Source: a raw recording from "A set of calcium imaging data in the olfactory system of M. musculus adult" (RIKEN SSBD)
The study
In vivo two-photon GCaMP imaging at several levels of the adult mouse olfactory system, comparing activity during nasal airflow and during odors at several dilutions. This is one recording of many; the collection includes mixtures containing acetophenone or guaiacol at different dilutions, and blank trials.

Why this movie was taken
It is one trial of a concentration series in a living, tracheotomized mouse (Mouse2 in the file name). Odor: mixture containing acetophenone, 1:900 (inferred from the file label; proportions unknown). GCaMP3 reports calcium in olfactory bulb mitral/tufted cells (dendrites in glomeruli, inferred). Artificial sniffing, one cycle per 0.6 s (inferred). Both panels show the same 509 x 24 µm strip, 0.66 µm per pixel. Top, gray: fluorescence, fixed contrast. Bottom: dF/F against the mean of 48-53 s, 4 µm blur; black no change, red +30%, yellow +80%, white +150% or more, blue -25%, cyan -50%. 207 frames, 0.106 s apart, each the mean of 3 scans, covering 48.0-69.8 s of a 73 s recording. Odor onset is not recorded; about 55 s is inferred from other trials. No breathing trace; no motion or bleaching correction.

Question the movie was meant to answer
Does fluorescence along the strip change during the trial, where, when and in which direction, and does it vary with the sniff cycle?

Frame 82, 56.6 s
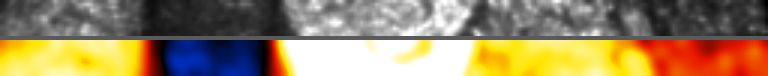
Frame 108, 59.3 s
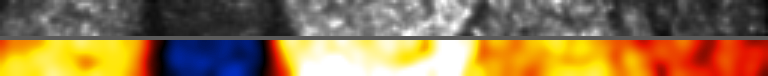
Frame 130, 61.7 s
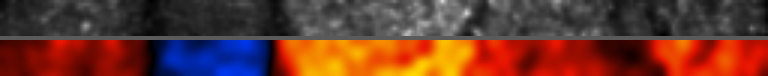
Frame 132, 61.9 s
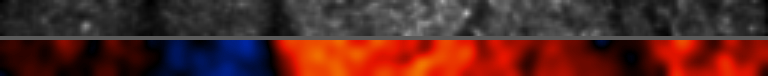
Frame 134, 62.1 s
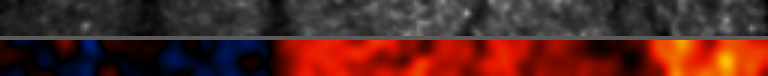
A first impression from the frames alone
One glomerulus responds in two parts: the flank that lags during odor dominates the afterresponse. Frames: at 56.0-57.3 s the flank nearest the third rises later and less than the middle and far side. Through 57.9-61.0 s the strongest dF/F stays on the far side. From 61.7-62.4 s the order flips: the near flank stays high while the middle drops. It remains the strongest area at 62.8-64.0 s and through about 67.8 s. Established knowledge: sister tufts in a glomerulus share receptor-neuron input, and GCaMP signal from mitral and tufted dendrites mixes cells that can differ in timing. Inference: the flank may hold different sister cells or compartments, with late, sustained excitation or release from inhibition. It may instead be a second glomerulus overlapping the focal plane. The area looks too wide for a sub-micrometre edge shift alone, although a focus change is untested.

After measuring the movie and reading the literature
One glomerulus, two parts with different odor timing
In one mouse, a 25-µm strip along one edge of a smell-processing unit brightened less than the rest of that unit in all four odor trials examined and kept relatively more of its signal once the odor ended, clearly overtaking the rest in two; whether the strip belongs to the same unit, an overlapping neighbour or stray background light cannot be told from these movies.

First, what is missing: no z-stack, cell-specific label or second mouse exists here, so the anatomy of the flank is untested. And one correction went against the claim: subtracting gap fluorescence abolishes the immediate flip in both guaiacol trials.

A glomerulus gathers axons from sensory neurons carrying one receptor and the tufts of the mitral and tufted cells they drive. It is usually imaged as one signal. The first reader saw the fourth glomerulus respond in two parts, and the main movie agrees.

With acetophenone mixture 1:900, the 25 µm next to the third glomerulus rises less than the far side (1.28 against 1.77 at 56-57.3 s), then exceeds it after odor (0.49 against 0.25 at 61.7-62.4 s). Before odor they differ by at most 0.054 over a sniff. "Lags" needs trimming: half-rise is 30-60 ms later, less than a frame.

Across four odor trials of this one mouse, the flank responds less in 4 of 4 and has a higher after/odor ratio than the middle in 4 of 4, with a border at 344-349 µm. The immediate flip has the right sign in 4 of 4, but survives gap subtraction in 2 of 4, both acetophenone. Later dominance over the far side appears in 3 of 4. The blank shows no odor-window split, yet its parts separate by 0.13 at 54.9 s, as much as the raw guaiacol flips.

The display did not create this: it was measured from the gray panel, in both halves of the strip. Averaging three scans cannot make a difference lasting seconds, though undersampling limits the onset claim. The single optical plane could mix depths, and the undisplayed detector offset rescales dF/F without reversing order.

A saturating or slower indicator fails. In-plane shift is at most 0.15 pixel, but the flank's texture changes more than the far side's, so local focus, new structures or background remain possible.

No septum divides the profile and most signal is shared, which suits sister tufts. The right-hand glomerulus trace improves prediction of held-out trials (16.2 to 12.6), which suits an overlapping glomerulus, but an unrelated glomerulus also helps (13.6). I give sister tufts 37%, a second glomerulus 30% and background 25%.

The source paper was not found. Sister-cell diversity is published; PMC6597857 is nearest. Only a fixed sector inside one glomerular profile would be new, and the search for it was narrow.

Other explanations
1. Out-of-focus glow or neuropil in the flank (about 25%). For: gap fluorescence is large (0.087 vs 0.149 in near); subtracting it abolishes the 61.7-62.4 s flip in both Gua trials; the gap trace improves in-sample fit in 4 of 4. Against: the flip stays in both Acp trials and the 62.6-65 s excess stays in Gua 1:300 (+0.16); the gap barely improves held-out fit (16.2 to 15.8); none of the other six rims shows a consistent comparable excess. Bleed from glomerulus 3 gets weight 0 with far in both Acp trials and Gua 1:2700, but 0.09 in Gua 1:300, and no held-out gain.
2. Local focus or motion change locked to odor (about 6%). For: near texture changes more than far; z unmeasured. Against: in-plane shift at most 0.15 px.
3. Same activity through a slower or saturating indicator (about 1%): a static curve fails the rise/after comparison; low-pass fits leave +0.09 to +0.31 at the flip.
4. Noise or spontaneous drift (about 1% for Acp 1:900). Not excluded for the raw flip in Gua 1:300 and 1:2700 given the blank's 0.13 excursion.

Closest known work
Nearest: PMC6597857 (opened, passages): same - sister superficial tufted cells of one glomerulus differ in onset, rise and duration under artificial inhalation; it cites Dhawale 2010 for sister mitral cells. Differs - somata and inhalation averages; no fixed border inside a glomerular profile or post-odor order change in the passages read. Left as new, if anatomy holds: only the fixed sector and its odor/after balance.
PMC5890244 (opened, passages): sister M/T cells of the M72 glomerulus respond with diverse timing and sign; spikes, first sniff only, no tuft position or after-signal.
PMC8059884 (opened, passages): prolonged and suppressive time courses at glomerular tufts; varies between glomeruli, not sectors of one.
PMC3578271 (opened, passages): OFF responses in juxtaglomerular cells and 2% of glomerular regions; not M/T tufts, not split.
PMC6175855 (opened, passages): one genetically identified glomerulus, neuropil treated as one input signal.
PMC10448113 (opened, passages): Xenopus multi-glomerular wiring; no sectors within a glomerulus in the passages returned.

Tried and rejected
Rejected: static saturation, low-pass of the same trace, in-plane motion, clipping, a general rim effect. Withdrawn after rechecking: that the flip survives gap subtraction in three trials, that the blank keeps the parts fully together, and that the glomerulus 6 template favours a second glomerulus as strongly as it seemed. Rejected as discriminators: slow correlations and sniff-phase lag. Not testable: z motion, second mouse, cell identity, other dilutions. Searches for compartments within a mouse glomerulus gave no direct match; limited to open titles and abstracts.

